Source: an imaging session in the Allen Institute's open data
# Inhibition in the visual cortex of a long-distance runner

Running switches on the inhibitory neurons of mouse visual cortex. That is usually studied in the seconds around the start of a run. The mouse in this session ran about 1.5 km in 76 minutes, including one stretch of 21 minutes, and also took rests of up to eight minutes. Its inhibitory cells could therefore be followed far into both states. They stayed well above rest to the end of the long run, but the boost rode on a slow swell and ebb that showed in running and stillness alike. During long stillness they sank below their usual resting level.

Running also changed how the cells related to one another. In the moving animal, a minority of about 6% tended to rise when the film let the other inhibitory cells fall quiet. In the still animal this opposition was much weaker.

## The cells and the experiment

Inhibitory neurons set how strongly, and when, cortical pyramidal cells can respond. Parvalbumin cells mainly inhibit cell bodies, and somatostatin cells inhibit dendrites. VIP cells mainly inhibit other inhibitory cells, while neurogliaform cells, common near the surface, supply slow and diffuse inhibition. Here all of these families were targeted together with the calcium indicator jGCaMP8s. The recording cannot tell them apart, so every cell-type assignment below is a guess.

The sample is 823 cell bodies in primary visual cortex of one eight-month-old male. They lay in eight planes, each 400 µm across, from 42 to 382 µm deep, which is roughly layer 1 to layer 4. Each was imaged about 9.5 times a second. The head-fixed mouse had no task and could run on a disc as it pleased. It saw 55 film clips once each and, in the middle of the session, one 81-second film 20 times in a row. An eight-week period of water restriction had ended three days earlier, so the mouse had probably already been through task training.

The mouse ran, meaning faster than 10 cm/s, for 54% of the time, at a median of 61 cm/s. A "run" below is a stretch with no break longer than 20 seconds. Activity is given as fluorescence above each cell's resting level, taken while the films played and the mouse sat still, at least 20 seconds after running. These levels leave out the first nine minutes, when fluorescence was falling steeply in running and pauses alike. Values are for the median cell unless stated, and they are not firing rates. No pupil or eye measurements were available.

## The boost from running rides on a slow tide

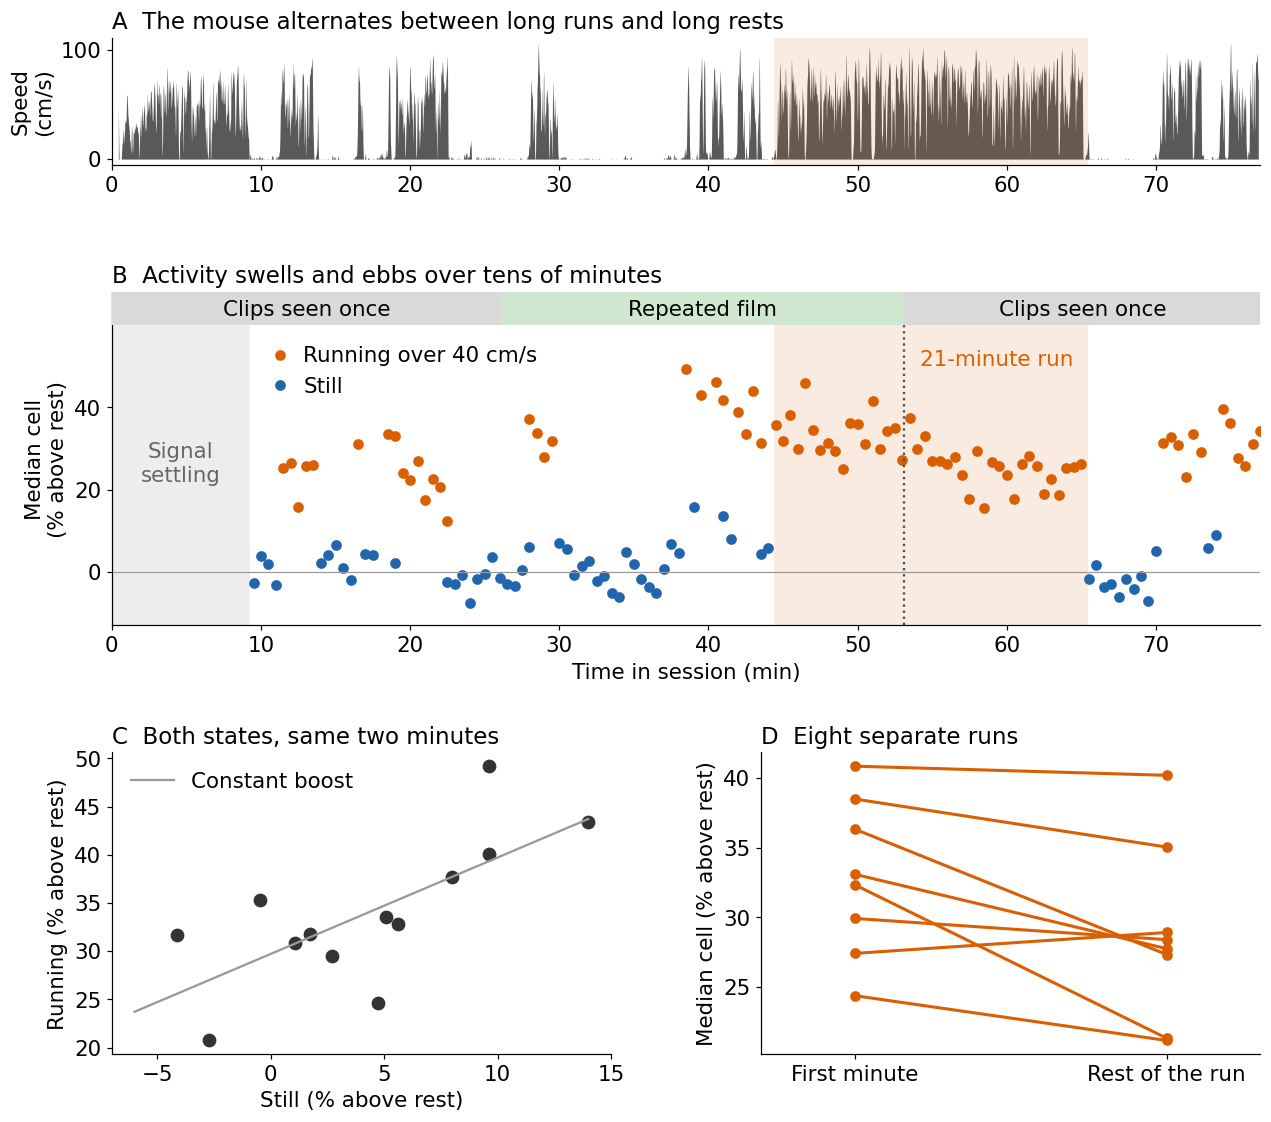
Running raised activity in 749 of the 823 cells (91%), judged against the same running record shifted in time. The median rise was 27%, and the middle half of the cells rose by 16 to 42%. Only 11 cells were lowered, too few to establish a suppressed class. A broad rise is expected: all three major inhibitory families increase their activity with locomotion during visual stimulation (Pakan and colleagues, 2016, PMC5030095).

The level reached was far from fixed (panel B). During fast running the cells stood 25% above rest between minutes 11 and 23, and 42% between minutes 38 and 44. In the still moments of those same periods they stood at 2% and 11%. Across 13 two-minute stretches containing both states, the two levels moved together (correlation 0.7), with fast running adding about 30 percentage points to the still level (panel C).

The long run began as this swell was subsiding. In its first two minutes the cells stood 34% above rest. In its last five minutes they stood at 23%, and 89% of them had declined. The mouse had not slowed: its fast running averaged 64 cm/s at the start and 71 cm/s at the end. After a rest of nearly five minutes, the cells began the next run at 32%.

This need not mean that the drive from running wore out. Activity in stillness fell too, from 6% in the minute before the run to zero in the minute after. The pictures also changed. For the first nine minutes of the run the repeated film was playing, and the response to identical frames slipped by only three points. Most of the fall came in the few minutes after new clips took over. One long run cannot separate the effects of its duration, the pictures and the slow tide.

A small early excess was more consistent. In seven of the eight runs long enough to compare, activity was higher in the first minute than afterwards, averaging 33% against 29% (panel D; p = 0.02). The difference was similar when film frames were matched.

Simple dimming of the tissue fits the slow changes poorly. Steady bleaching would not reverse, and the focal planes ended within 4 µm of where they began. Over the long run, the fifth of cells that earlier runs had excited most lost 11% of their total brightness, and the bottom fifth lost 5%. But blood vessels alter two-photon signals during locomotion (Yogesh and colleagues, 2025, PMC12119086), and neither this nor a reversible dimming of the indicator can be excluded.

If the tide is neural, a slow change in arousal is the likeliest cause. The early excess suggests a drive with one lasting part and one that wanes. In other work, cholinergic axons in cortex stayed active throughout walking, whereas noradrenergic axons began to decline after its onset (Reimer and colleagues, 2016, PMC5105162). Extending that to minutes is a guess, and adaptation within the inhibitory cells would look similar.

## Small movements do much of what a sprint does

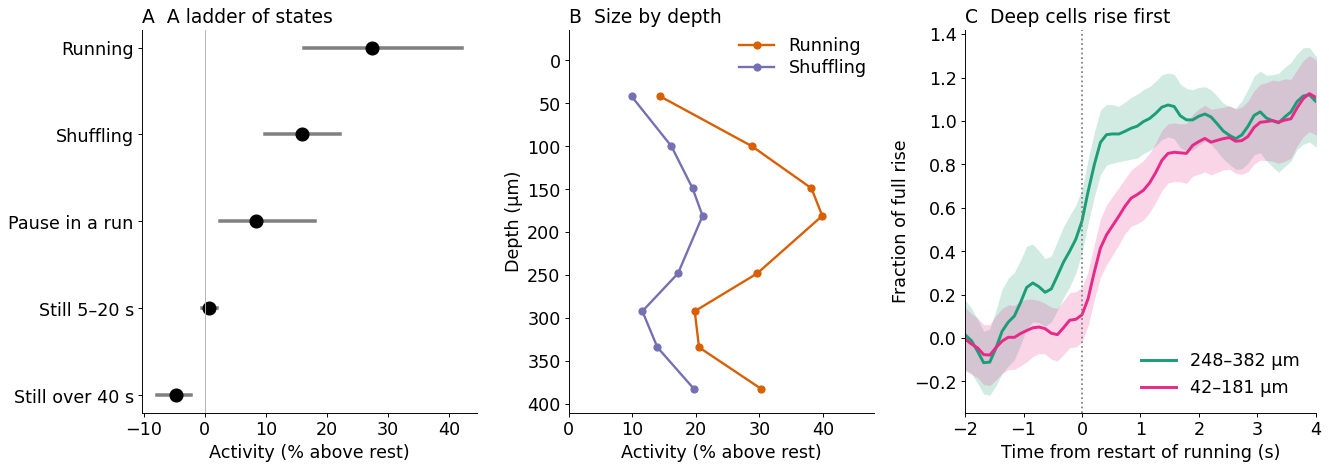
The cells did not work as a speedometer. They were already 21% above rest at 10 to 25 cm/s and reached only 31% above 85 cm/s. Even shuffling, small movements of the disc during rests that averaged under 3 cm/s, lifted them by 16%. That is more than half the effect of running, at a twentieth of the speed (panel A, where bars span the middle half of the cells). The share was similar when the film frames were matched.

Shuffling in the middle of a rest actually raised the cells more than a motionless pause in the middle of a run. One to five seconds into such a pause they had already dropped to 8% above rest. Much of the boost therefore depends on movement in the present moment.

Stillness had a slow course of its own. The cells stood 4% above rest in the first few seconds after a small movement, about 1% above after 5 to 20 seconds, and 5% below after more than 40 seconds. Every depth showed this descent. It appeared in four of the five motionless spells that lasted over a minute, and the fifth began low.

The steep first step fits the report that cholinergic axons in visual cortex carry an essentially binary locomotion signal (Yogesh and Keller, 2024, PMC11281783). The slow descent probably reflects falling arousal. Stationary mice pass between alert and synchronised cortical states, and inhibitory subtypes respond differently to that change (Bugeon and colleagues, 2022, PMC9279161). Without the pupil, drowsiness and partly closed eyes cannot be separated here.

## Deep cells lead when a run resumes, upper cells rise furthest

The boost from running peaked in upper layer 2/3, at 38 to 40% in the planes 149 and 181 µm deep, against about 20% at 292 to 334 µm (panel B above). It was 14% in layer 1 and 30% in the deepest plane. Those last two values are uncertain, since each varies about threefold with how much of the glow from surrounding fibres is subtracted.

Timing followed a different order. Across 28 restarts after short pauses, cells at 248 to 382 µm were halfway through their rise by the time the disc reached 10 cm/s. Cells at 42 to 181 µm got there about 0.6 seconds later (panel C; 95% interval 0.4 to 1.0 seconds). The early rise of the deep cells need not be anticipation, because small movements can precede a run. Nor did every movement produce this sequence. At 61 small movements made from stillness, the two groups rose within about 0.1 seconds of each other.

The two sets of planes were imaged by different beams, which calls for caution. But the upper cells were not simply slow reporters: both groups reached half of their response to a change of clip in about 0.1 seconds. The deep lead at restarts also remained, at 0.4 to 0.9 seconds, whether none or all of the surrounding glow was subtracted.

One plausible arrangement is that inhibitory cells at all depths follow fast changes in thalamic and local excitation as movement begins. In deep cells, many of them presumably parvalbumin cells, that would be most of the response. Upper cells would add a slower response to neuromodulators as the run builds. Inhibitory subtypes that are most active in arousal are known to express more excitatory acetylcholine receptors and to send more axon into layer 1 (Bugeon and colleagues). This session shows the sequence but not its cause.

## Running reshapes the response to the film

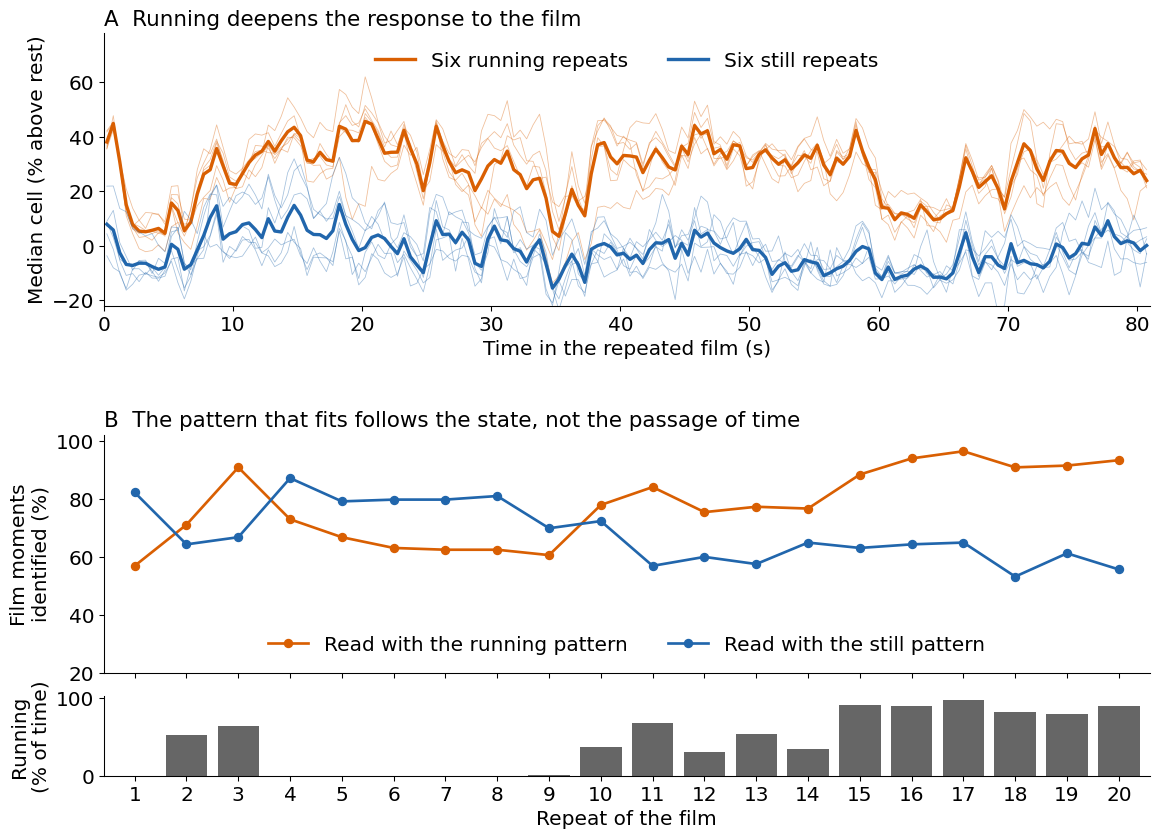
Nearly every cell followed the repeated film. In 816 cells (99%) the response repeated more closely than time-shifted responses did, and 92% still passed after the surrounding glow was fully subtracted. The mouse sat still through six repeats and ran through most of the last six, so the same pictures can be compared across states.

During running, the repeatable rise and fall of a cell's activity was 1.7 times as large, and it grew in 96% of cells. The correlation between a cell's responses on two single repeats doubled, from 0.15 to 0.29. The enlargement was greater in the upper four planes, at 1.7 to 1.9 times, than in the deepest three, at about 1.5 times.

This was more than a turn of the volume knob. After allowing for noise, a cell's still and running time courses correlated at 0.73, where pure amplification would give 1. The population pattern showed the same thing. It identified the moment of the film, to within half a second on a held-out repeat, 92% of the time during running and 81% during stillness. Chance is about 2%. When the pattern from one state was used to read the other, success fell to 60 to 64%.

Because the running repeats came late, this could have been drift or growing familiarity. An early run argues against both. On the third repeat the mouse ran for most of the film. That repeat was read at 91% by the running pattern from more than a quarter of an hour later, but at only 67% by the still pattern from the repeats around it. When the mouse settled into a long rest, the still pattern fitted best again (panel B). The running pattern also won on later repeats with only a third of the time spent running, so it may reflect alertness as well as movement.

The inhibitory population thus has two overlapping versions of the same film. Running probably changes the balance of inputs each cell receives, including inhibition from its neighbours. Changes in gaze or pupil size could also alter what reaches the retina. Running speed itself was weakly tied to the film, but allowing for it left the enlargement and the reshaping unchanged.

## A contrary minority fills the lulls

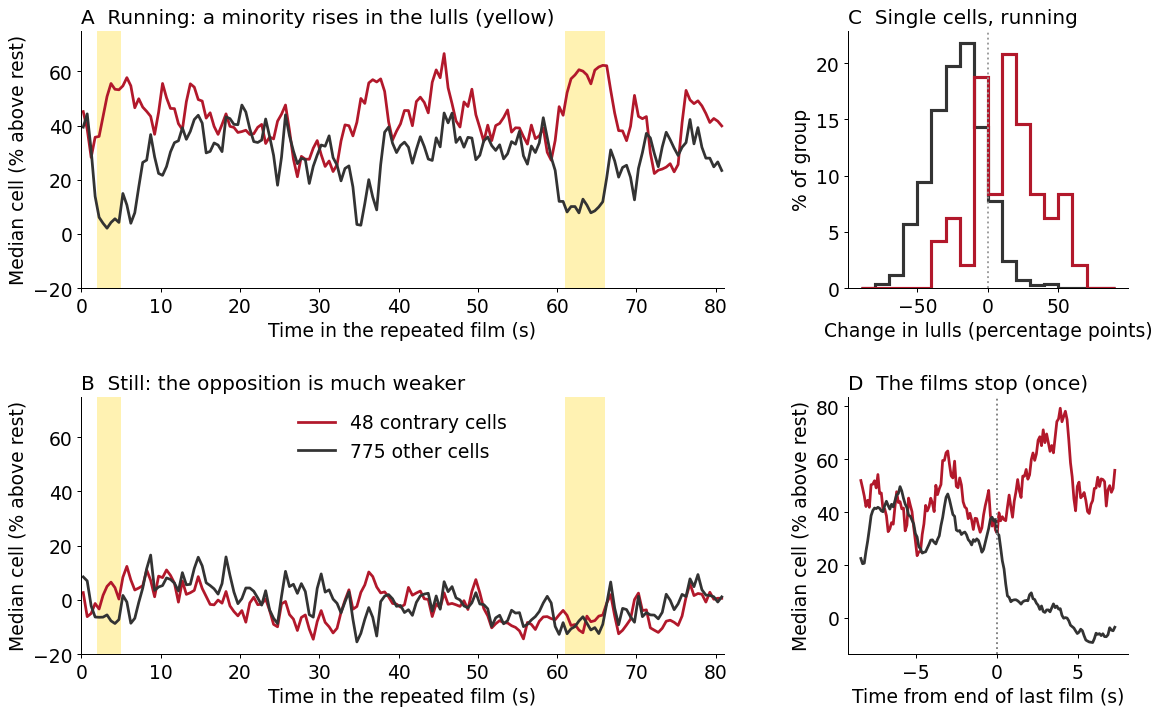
The repeated film contained two long lulls, at about 2 to 5 and 61 to 66 seconds, in which most inhibitory cells fell quiet together. The pictures were not available, so a lull is defined by the cells' response. The mouse ran equally fast inside and outside them, at about 54 cm/s.

For the majority, the effect of running depended on what was on the screen. It added about 30 percentage points through most of the film but only 17 in the lulls. These cells behave as if running amplifies a visual drive.

Forty-eight cells (6%) behaved differently. They were singled out because they moved against the population while the mouse ran during the once-seen clips, so the repeated film is an independent test. During running, the lulls lowered the other cells by 21 points but raised these contrary cells by 15. Of the 48, 33 rose. The group rose in five of the last six repeats and in both early repeats with running. It also rose in a shorter dip near 35 seconds.

In the still mouse the opposition was much weaker. The contrary cells kept a trace of it in the first lull, rising 3 points, but fell 8 points along with their neighbours in the second. Running added about 59 points to their activity in the lulls, more than three times what it added to the majority.

The size of the rise depends on correcting for the surrounding fibres, which dimmed by 22 points in the lulls. With no correction the group roughly held level, gaining at most 4 points. Some cells do brighten outright: across the whole sample, 37 (4%) rose reliably in the lulls without correction, and 81 (10%) with it. They look like the tail of a continuous range of cells, with no clear gap setting them apart.

The obvious candidates are VIP cells. These are driven by locomotion, prefer weak visual contrast, are suppressed by strong contrast, and exchange inhibition with somatostatin cells (Millman and colleagues, 2020, PMC7591255). On this reading, running supplies the excitation, vigorous scenes recruit inhibition that holds the cells down, and a lull releases them. In a still mouse there would be little excitation to release. Their depth is a reason for caution. Although VIP cells are common in upper layer 2/3, 22 of the 48 lay at 248 to 292 µm, in planes holding only 27% of the sample. The group may well mix several types.

## A change of clip is brief, the end of the films is not

A switch to a new clip produced a small, fast pulse of inhibitory activity. It averaged 3.5 percentage points, peaked within 0.4 seconds and was largely gone by one second. The population rose at 39 of 54 switches. Individually, 20% of cells rose reliably and 2% fell, the latter no more than chance. Deep cells responded about twice as strongly as upper cells, 4.9 against 2.2 points. That would fit a pulse arriving through the thalamic input to layer 4, though the surrounding glow showed the same gradient and may inflate it. The mouse did not reliably change speed at these moments.

The end of the last film had a far larger effect (panel D above). Over the following one to four seconds, 86% of the majority cells dropped, by a median of 26 points, which took them close to their resting level. The mouse was still running when the disc record ended, two seconds after the film. The contrary cells went the other way: 31 of 48 rose, and the group gained 19 points, or about 6 without the correction for glow. This happened only once, but it is what the lulls predict. With the screen presumably blank, most of the inhibitory network fell back and the minority did not.

## What this suggests about the circuit

In this one mouse, "running increases inhibition" covered several separable effects. Almost any movement recruited the network, with deep cells leading when a run resumed. The picture then determined which cells expressed that drive: the majority through most of the film, and a small opposing group in its lulls. Over tens of minutes, a slow tide raised and lowered the cells in both states.

If the contrary cells are indeed disinhibitory, the circuit would restrain pyramidal cells during vigorous scenes and free them during faint ones, chiefly when the animal moves. Pyramidal cells were not recorded, so that remains a hypothesis. It is also unknown whether the slow tide shifts inhibition relative to excitation, or carries the whole cortex with it.

